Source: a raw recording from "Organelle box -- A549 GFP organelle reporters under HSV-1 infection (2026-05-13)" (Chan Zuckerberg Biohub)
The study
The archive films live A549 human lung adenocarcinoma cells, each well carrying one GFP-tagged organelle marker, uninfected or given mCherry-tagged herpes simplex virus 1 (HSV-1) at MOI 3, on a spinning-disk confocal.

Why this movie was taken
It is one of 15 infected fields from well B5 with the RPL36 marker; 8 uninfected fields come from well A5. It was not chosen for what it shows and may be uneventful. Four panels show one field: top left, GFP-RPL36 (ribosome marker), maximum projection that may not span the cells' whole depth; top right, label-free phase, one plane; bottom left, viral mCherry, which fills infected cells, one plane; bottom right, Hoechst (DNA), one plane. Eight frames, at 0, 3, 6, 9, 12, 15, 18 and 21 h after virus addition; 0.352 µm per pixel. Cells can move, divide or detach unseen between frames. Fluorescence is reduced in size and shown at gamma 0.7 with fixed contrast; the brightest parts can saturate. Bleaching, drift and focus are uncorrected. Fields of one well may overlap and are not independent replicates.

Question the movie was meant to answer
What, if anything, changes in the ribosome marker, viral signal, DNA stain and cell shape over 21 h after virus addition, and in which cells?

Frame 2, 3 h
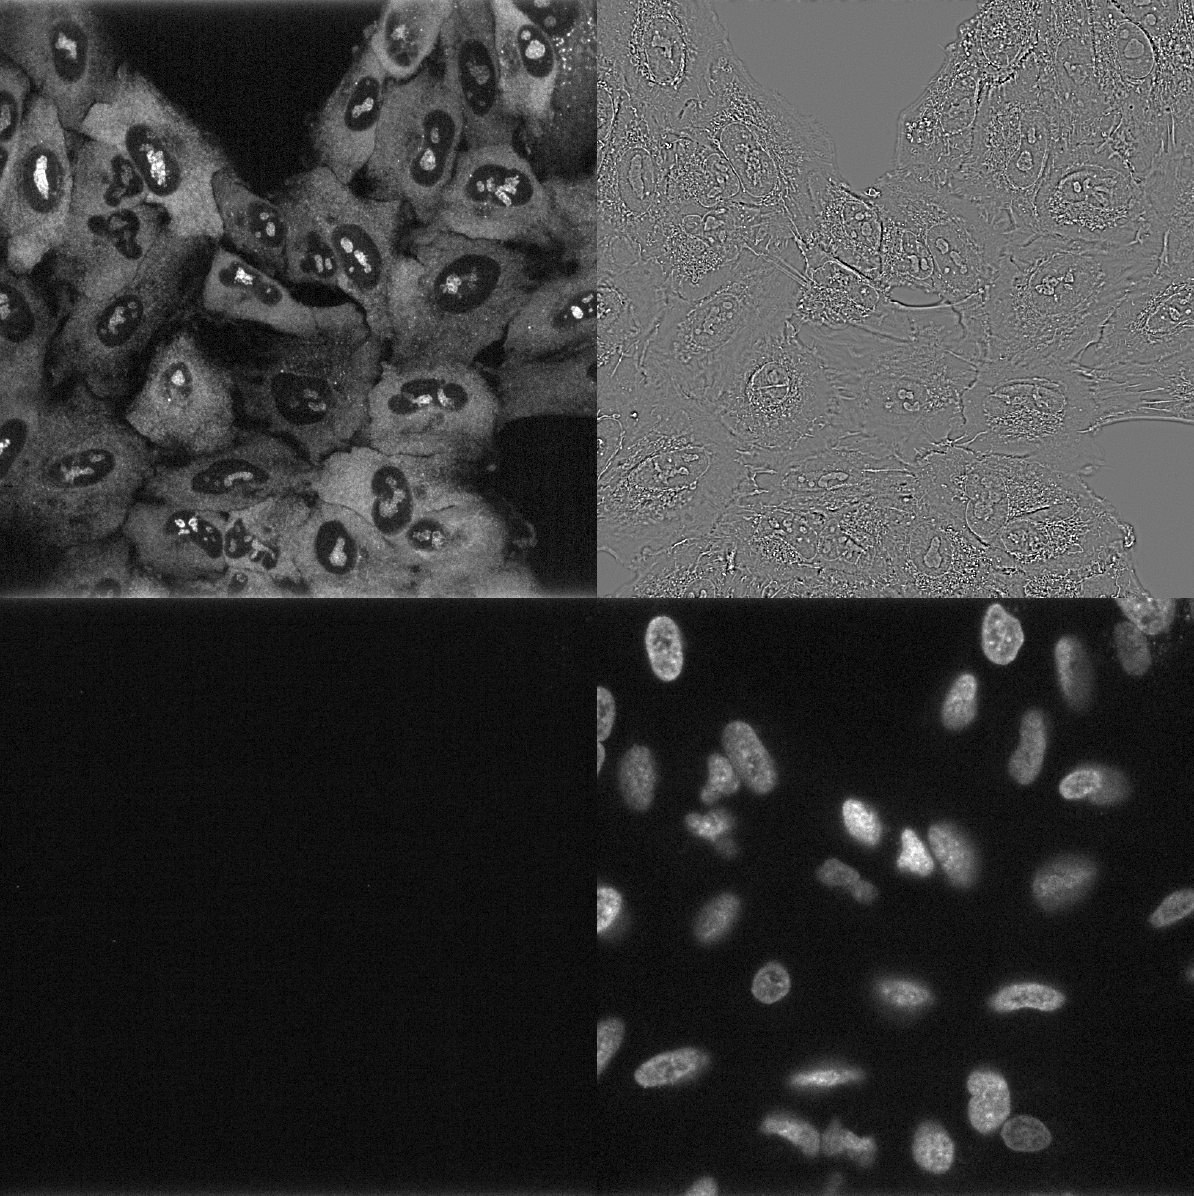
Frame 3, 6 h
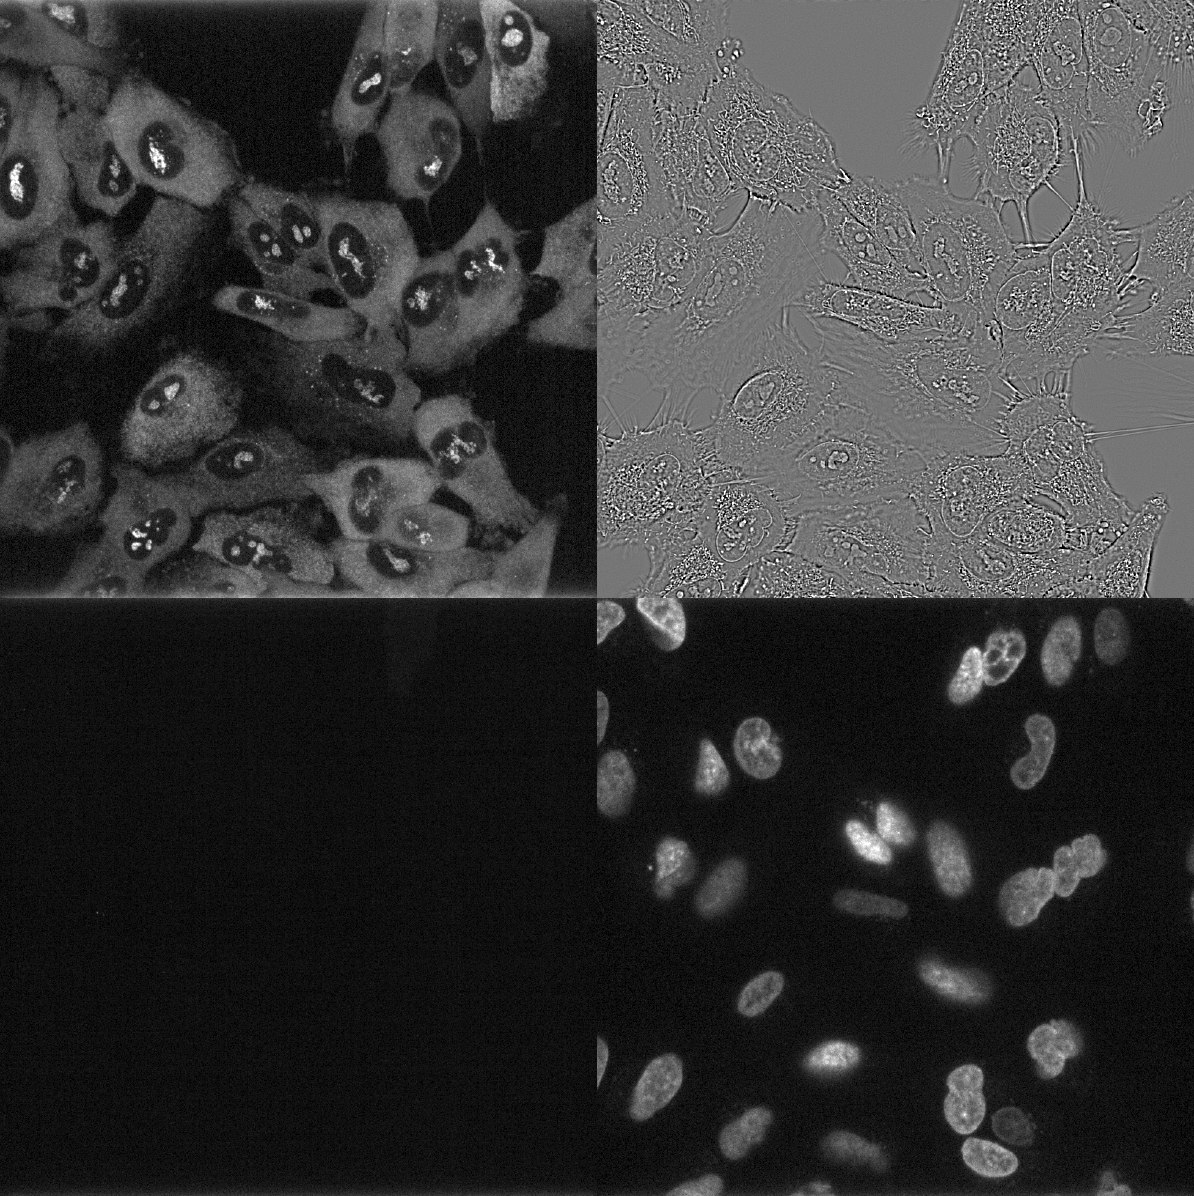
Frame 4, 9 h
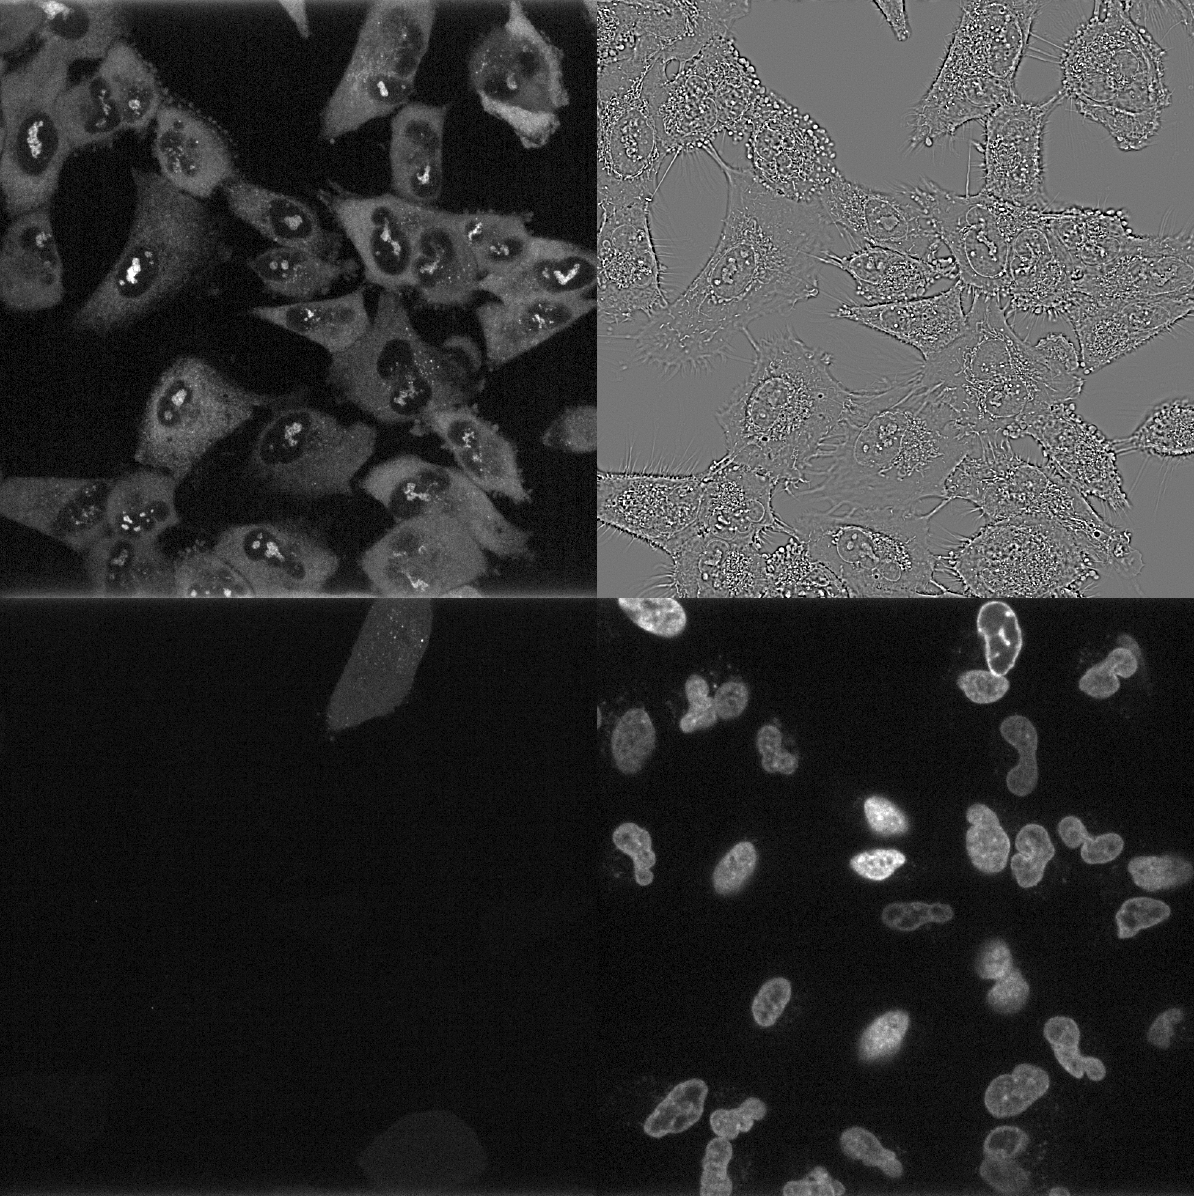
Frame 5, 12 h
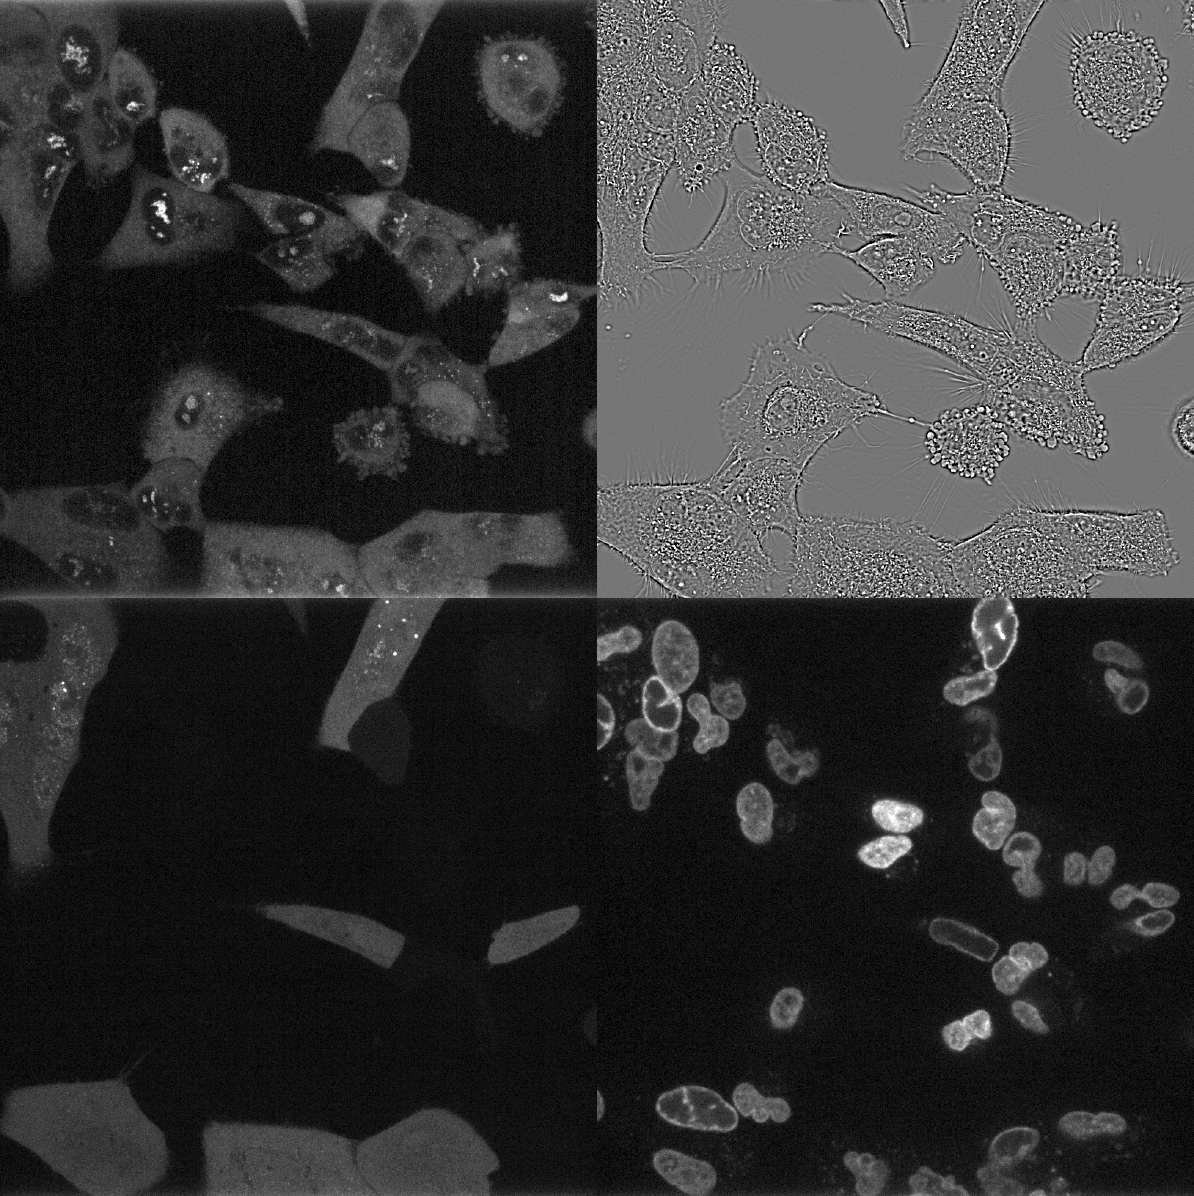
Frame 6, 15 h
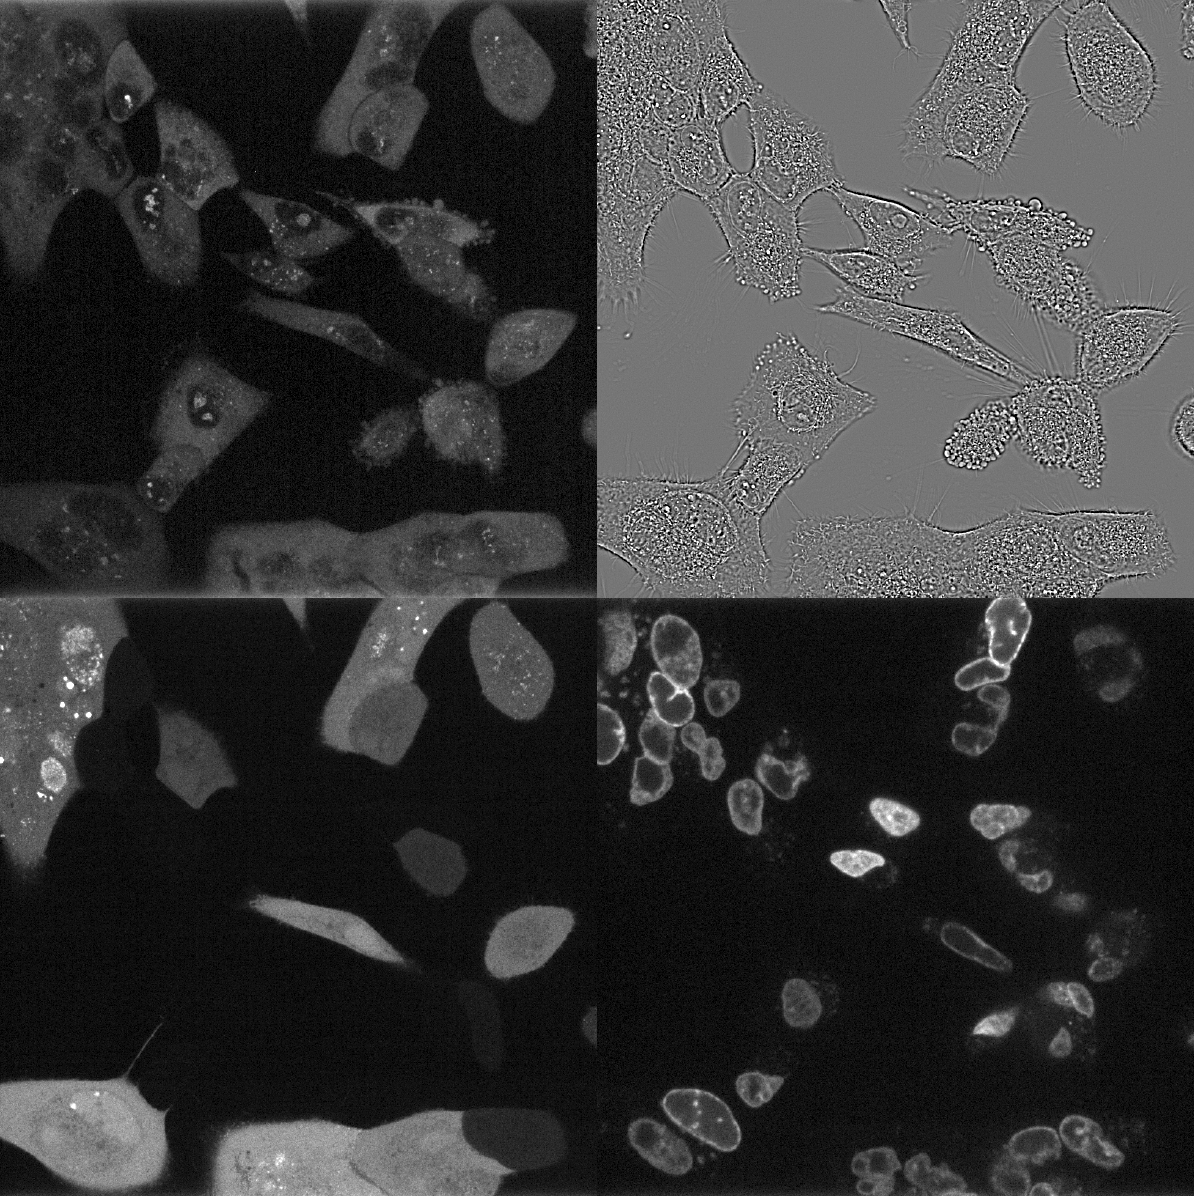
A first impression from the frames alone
The sheet retracts and nuclei become lobed before most cells show any viral reporter. Seen: from 6 h cells pull apart, leaving thin strands, and many nuclei become lobed, while only one cell is faintly mCherry-positive. Earlier notes record cover falling from 88% at 3 h to 76% at 6 h and 62% at 9 h, while uninfected fields keep filling. Many of the lobed nuclei still hold bright, compact nucleoli, so the shape change comes before nucleolar loss. Inference: either cells infected below reporter detection already have altered contractility or adhesion, or all cells respond to something shared, such as the inoculum, shed virus components, interferon or other secreted signals. Lobing together with retraction suggests that actomyosin force is deforming the nucleus, or that its lamina has softened.

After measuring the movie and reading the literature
Herpes-infected cells shrink before their virus reporter lights up
In three fields of one herpes-infected well the cell sheet pulls apart from 6 hours and half of the scored reporter-dark nuclei are lobed at 9 hours, while three uninfected fields fill in; nearly all remaining cells turn red later, so many were probably already infected, though this was not tested.

What could not be tested comes first. No immediate-early reporter, mock inoculum or inhibitor exists in this record, and 3 h frames do not permit safe cell-by-cell alignment, so infection of the reporter-dark cells and the mechanical cause are inferred. Objective solidity also failed to show the lobing (9 h: 19/42 vs 20/64); that result rests on scoring shuffled crops by eye.

Seen. Three of three infected fields, all from one well, retract; none of three uninfected fields does overall. In this field cover falls from 0.87 at 3 h to 0.75 at 6 h and 0.68 at 9 h; the 6 h step is smaller in the other two. Phase shows gaps crossed by retraction fibres. At 6 h the reporter covers 0-12% of cell area, but in B5_11 it already covers 54% at 9 h.

Among reporter-negative nuclei, 21 of 42 were scored lobed at 9 h, against 4 of 61 in uninfected fields; 19 of 32 against 0 of 17 among sharp nuclei. At 6 h it was 13 of 57 against 2 of 54, but at 3 h already 11 of 62 against 2 of 50. The clear rise is therefore at 9 h, after retraction began, not at 6 h. Sixteen of 21 lobed nuclei kept nucleolar contrast, though the median was already lower (2.46 vs 3.02).

Could the imaging produce it? Partly. Hoechst and mCherry are single planes: thickening cells change the nuclear section, infected nuclei sharpen more than controls, and faint reporter can fall below the fixed display range. The GFP maximum projection hides thin lamellae, but phase gaps are independent of it.

Inferred, about 75%: most retracting cells were infected but not yet reporting. At 21 h, 42 of 44 remaining nuclei were positive, and one dark, lobed group at 9 h lit up later. Against this, no sub-threshold signal was found at 6 h, positive nuclei at 9 h were less often low-solidity than negative ones (4/20 vs 19/42), the well differed at 3 h, and lost cells and secondary spread are unaccounted for. A shared or well-level response remains possible (17%).

The record has no paper. The nearest opened work, PMC6249643, reports HSV-1 cytopathic effect in HeLa from 8-10 h; PMC7948757 shows early expression preceding a late reporter. I read passages only. What is left as new is the order in A549 fields: retraction, then lobing in reporter-negative cells. It is a modest addition to ordinary cytopathic effect.

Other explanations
1. Shared response (inoculum, secreted signals) or plain well-to-well difference, about 17%. For: one well each, no mock, excess lobing at 3 h (11/62 vs 2/50). Against: cover held or rose from 0 to 3 h in 3 of 3 infected fields, so no immediate spreading defect; near-universal reporter later. A delayed paracrine effect added to infection is not excluded.
2. Optical or segmentation artefact as the full explanation of lobing, about 8%. For: Hoechst is one plane, and infected outlines sharpen from 0.11 at 0-3 h to 0.18 at 9 h, controls only to 0.12, so thicker cells and a changed section can expose existing folds; solidity found no difference. Against: sharp nuclei alone at 9 h, 19/32 vs 0/17; GFP nuclear shadows in a few cells change likewise.
3. GFP dimming as the cause of the cover loss: rejected as the whole cause (phase gaps). Detachment contributes and was not separated from shrinkage.
4. Actomyosin force, lamina softening or slack envelope after loss of spreading: untested; no actin, lamin or force channel.

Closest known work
Nearest: PMC6249643 (opened, passages only): HSV-1-GFP (CMV promoter, MOI 10) in HeLa; cytopathic effect from 8-10 h. Same: early cytopathic shape change. Differs: other cell, fixed times, no nuclear lobing or reporter-negative comparison in the passages read.
PMC7948757 (opened, passages only): ICP0-eYFP/gC-mCherry virus in HFF; ICP0 at 2-3 h, gC later; microtubules and actin stress fibres remodelled; rounding mentioned. Differs: no sheet cover or nuclear shape in the passages read.
PMC10901367 (opened, passages only): neurons, YFP onset 3.3 h and late RFP 9.4 h on average at the top dose; no shape.
PMC6832731 (opened, passages only): chromatin margination and nuclear swelling; no lobing in the passages read.
PMC10317221 (opened, passages only): rounding and broken contacts are absent in a VP22-null virus with late translational shutoff (human fibroblasts).
PMC13228041 (not opened, abstract opening only): GRWD1 promotes lamin A/C degradation in HSV-1 egress.
Left as new: only the field-level order in A549 cells, retraction, then excess nuclear lobing at 9 h in reporter-negative cells.

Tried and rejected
Global-threshold solidity and half-maximum solidity: contaminated by touching nuclei, mitoses and debris, and negative at 6, 9 and 12 h; I then scored shuffled crops, so the positive lobing result rests on my eye. Counting clusters as lobed removes the 3 h and 6 h differences (13/62 vs 5/50, p=0.13; 14/57 vs 10/54, p=0.49) and keeps 9 h (23/42 vs 8/61, p<0.0001). Sharp-only at 6 h: 12/34 vs 1/15, p=0.04 for single nuclei, 13/34 vs 3/15, p=0.32 with clusters. Sub-threshold mCherry at 6 h in B5_7: nuclei 1.1, background 1.1, so no direct evidence of hidden infection was found. Not run: per-cell alignment to mCherry onset; scoring at 0 h; the other 3 listed uninfected fields and B5_9. Last literature search refused.

